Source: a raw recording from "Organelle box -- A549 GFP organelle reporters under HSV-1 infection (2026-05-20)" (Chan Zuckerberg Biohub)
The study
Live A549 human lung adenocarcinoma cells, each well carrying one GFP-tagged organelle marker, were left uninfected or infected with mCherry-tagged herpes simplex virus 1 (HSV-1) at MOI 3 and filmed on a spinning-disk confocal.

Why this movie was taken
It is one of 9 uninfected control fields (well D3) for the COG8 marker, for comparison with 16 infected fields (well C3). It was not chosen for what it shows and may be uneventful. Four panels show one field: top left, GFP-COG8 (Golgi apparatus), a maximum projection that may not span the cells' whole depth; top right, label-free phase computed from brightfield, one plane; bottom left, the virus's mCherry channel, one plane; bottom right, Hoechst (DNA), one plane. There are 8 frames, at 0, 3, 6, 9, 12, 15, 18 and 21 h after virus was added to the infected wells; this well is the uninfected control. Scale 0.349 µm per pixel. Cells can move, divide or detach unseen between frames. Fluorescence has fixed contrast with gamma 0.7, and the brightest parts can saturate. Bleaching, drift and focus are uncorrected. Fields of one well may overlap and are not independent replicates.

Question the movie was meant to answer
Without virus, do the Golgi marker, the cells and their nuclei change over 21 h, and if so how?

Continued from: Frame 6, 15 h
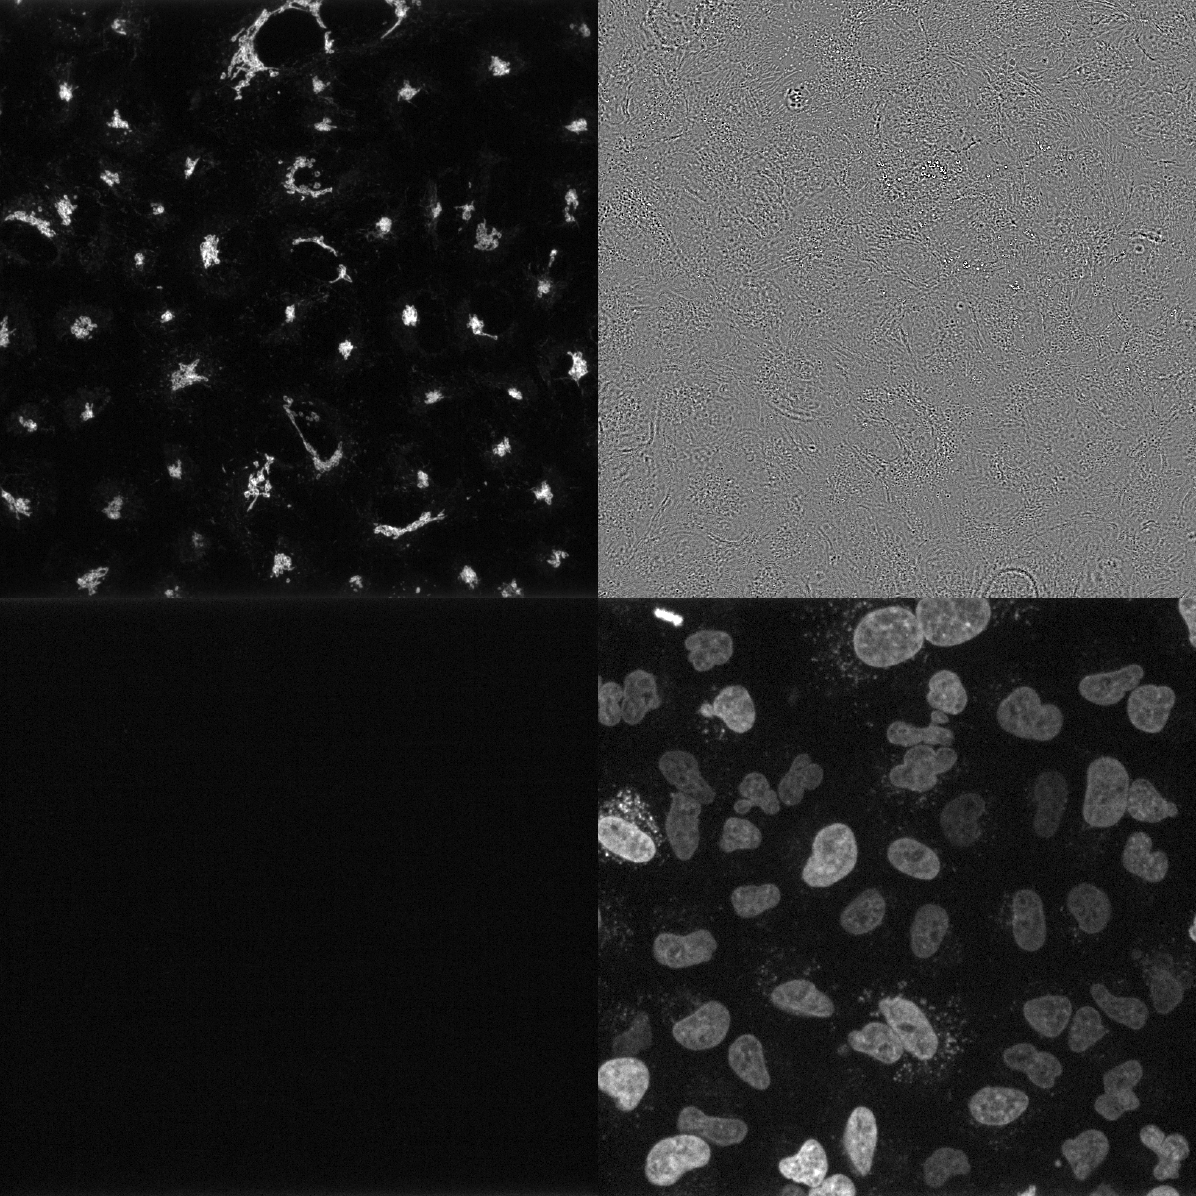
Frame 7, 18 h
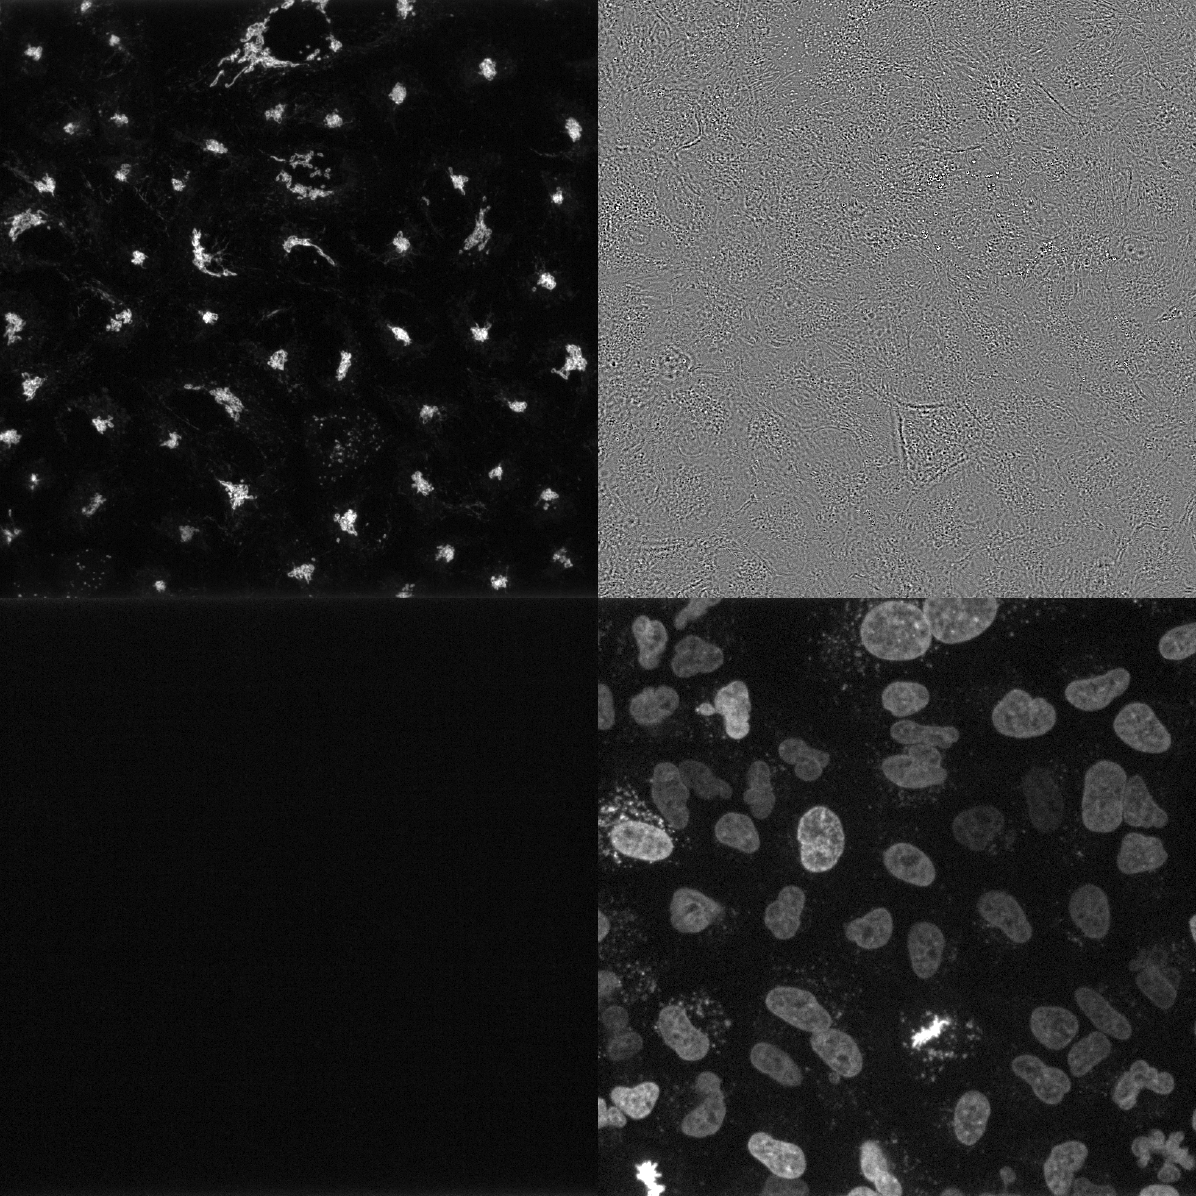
Two more uninfected cells have entered mitosis and taken their Golgi apart, one of them starting from an extended ribbon. That cell sits where a bright oval nucleus had a long V-shaped ribbon at 15 h. It is probably the same cell whose ribbon lengthened at 3 h and encircled its nucleus at 6 h, so its Golgi had been extended for many hours before it divided. It has now rounded into a thick-edged cell with a ragged plate of condensed chromosomes, and its GFP-COG8 is reduced to scattered puncta. The Hoechst puncta around its nucleus remain, so they are probably organelles such as lysosomes rather than chromatin shed in division. Another cell at the field edge has irregular condensed chromosomes, in prometaphase or metaphase, and sparse COG8 specks.

The 15 h metaphase has given way to two probable daughters with compact Golgi. No separate small body remains between the lobed daughters, so a micronucleus looks less likely, although it could be out of plane.

Interphase ribbons still reshape: the long strip has probably compacted, while another cluster has stretched. The budded nucleus is more lobed again, and one petal-shaped nucleus keeps a compact Golgi, so nuclear lobing does not require Golgi dispersal. mCherry stays essentially empty.

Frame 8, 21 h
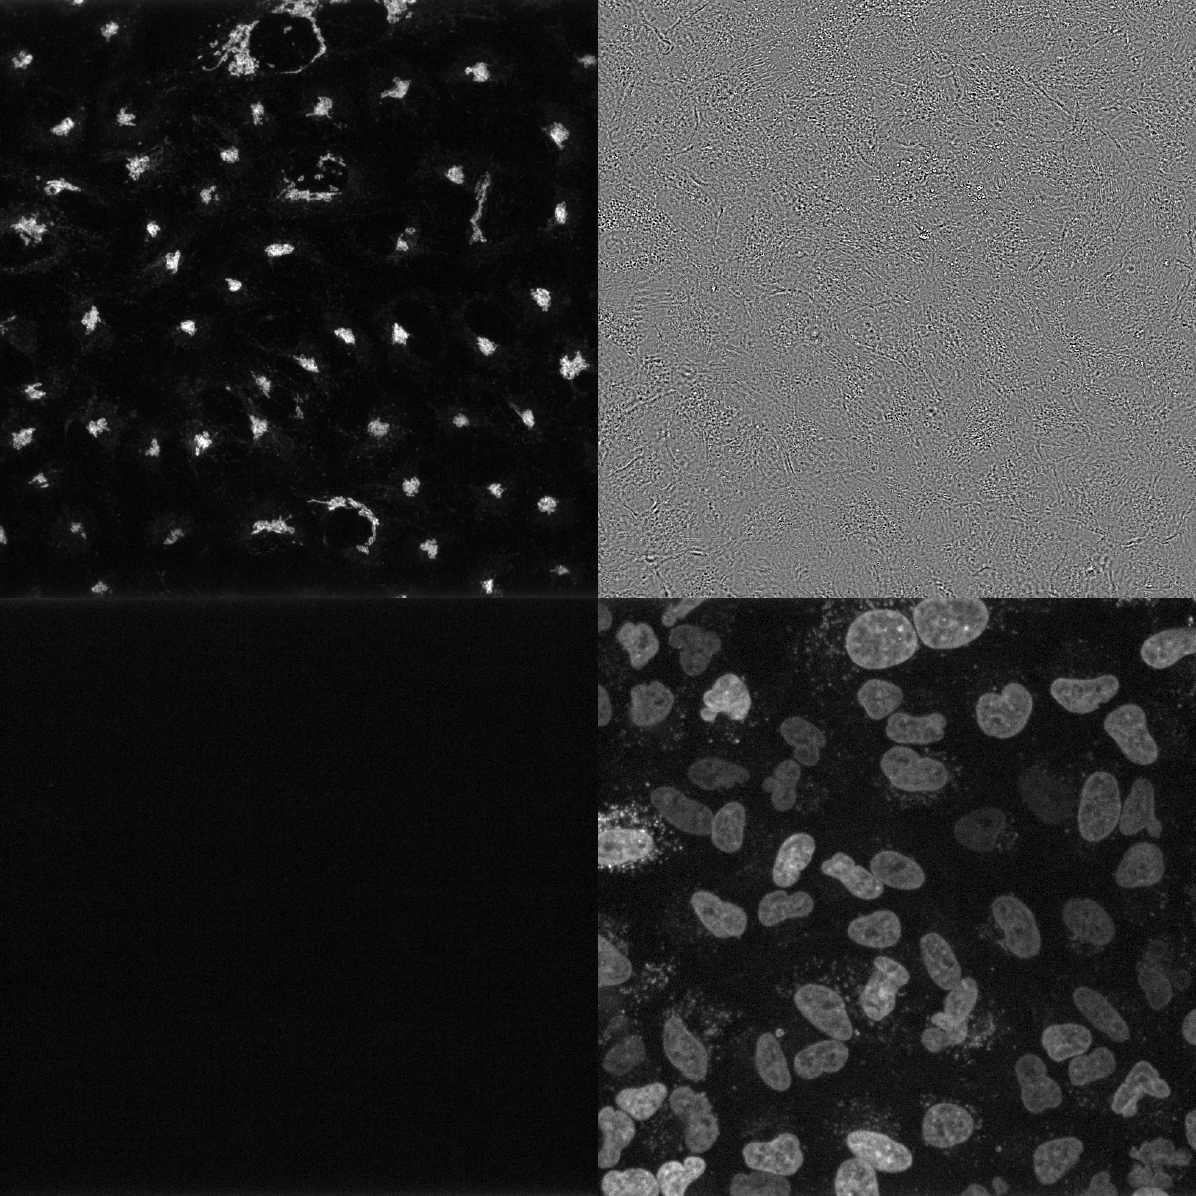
The uninfected cells have completed the divisions seen at 18 h, and their Golgi complexes are regathering once more. Near the former metaphase plate lie two new lobed nuclei, probably its daughters, though Hoechst puncta remain beside only one and the pairing is uncertain. The rounded cell has flattened, and small GFP-COG8 clusters have replaced its scattered specks. The condensed chromosomes at the field edge have likewise become two decondensed nuclei. A bright oval nucleus with a curved Golgi strip has also given way to a bright pair, probably after an unseen division.

Interphase ribbons still reshape without mitosis: one compact cluster has spread into an arc about 27 µm long around its round nucleus, while a long ribbon has contracted. One interphase cell still has a COG8 ribbon of separate, partly ring-like pieces, as it has since 0 h, without dividing. The budded nucleus is more compact but still notched, and the petal-shaped one persists.

Over 21 h, near-complete Golgi dispersal was thus mitotic and reversible, while extended or patchy ribbons and nuclear lobing also arose without virus. mCherry stays essentially empty. A stretched or patchy Golgi, or a lobed nucleus, would therefore not by itself identify infection.

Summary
Uninfected A549 cells closed their sheet and multiplied while remodelling the Golgi continuously. At 0 h most GFP-COG8, marking Golgi membranes, lay in one compact cluster beside each nucleus. In other work, dynein and microtubules hold the Golgi there [PMC8834581] and mitotic kinases disassemble it [PMC9263219]. Cells spread into open spaces, closing the smallest gaps by 3 h and the largest by 9 h. At 6 h, three metaphase cells, a probable prometaphase and a separating chromosome pair had COG8 reduced mostly to haze and puncta. By 9 h most probable daughters had compact clusters. The cycle recurred in mitoses caught at 12, 15 and 18 h, each followed within three hours by probable daughters with mostly regathered Golgi. Between divisions, ribbons stretched, curved round nuclei or compacted. By 21 h the field held nearly twice as many nuclei, typically about a quarter smaller in area and with about half the Hoechst signal per nucleus of 0 h, and mostly compact Golgi. Division is the main visible source, although migration probably contributed.

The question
Yes: without virus, all three change. Cells spread, crowd and divide; nuclei condense, separate and become lobed, and although some smooth again, lobed nuclei are commoner at 21 h than at 0 h. The Golgi disperses in mitosis, then regathers (6 to 9 h, 12 to 15 h, 15 to 18 h, 18 to 21 h). Some interphase ribbons are also long or patchy throughout, and one cell keeps a ribbon of separate pieces for 21 h without dividing, so mitosis explains near-complete dispersal but not every broken ribbon. The mCherry channel stays essentially empty. The movie answers clearly that these changes occur, but only partly how: three-hour gaps hide intermediates and make lineages uncertain, and one field cannot give reliable rates or show what infection adds.

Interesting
1. Extended ribbons do not reliably forecast division. Of 16 cells whose Golgi could be measured in the frame before they divided, ten had compact clusters about 8–11 µm across and six had ribbons of about 14–23 µm. One of the six had been extended since 3 h but reached metaphase only at 18 h, and two other cells kept extended or patchy ribbons to 21 h without dividing. A modest excess before mitosis remains possible, since usually 10–25% of all clusters are that long, but confidence is low. Test with a FUCCI cell-cycle reporter and minute-scale imaging.

2. Many probable daughters have lobed nuclei, from 9 h onward. Uneven envelope reassembly, or stress from Hoechst and light, could cause this. The lobing is clear; its cause is not. Compare Hoechst-free cells with tagged histone and lamin under different light doses.

3. An apparently binucleate cell keeps two large nuclei and an extensive shared ribbon from 6 to 21 h without visible division. It may be polyploid and arrested after failed cytokinesis; in other cells, forcing mitosis without prior Golgi unlinking produces binucleation [PMC10941482], but this movie does not show how the cell arose. I am fairly confident it persists, but unsure of arrest. Test with a membrane marker, DNA content, EdU and p21 staining.

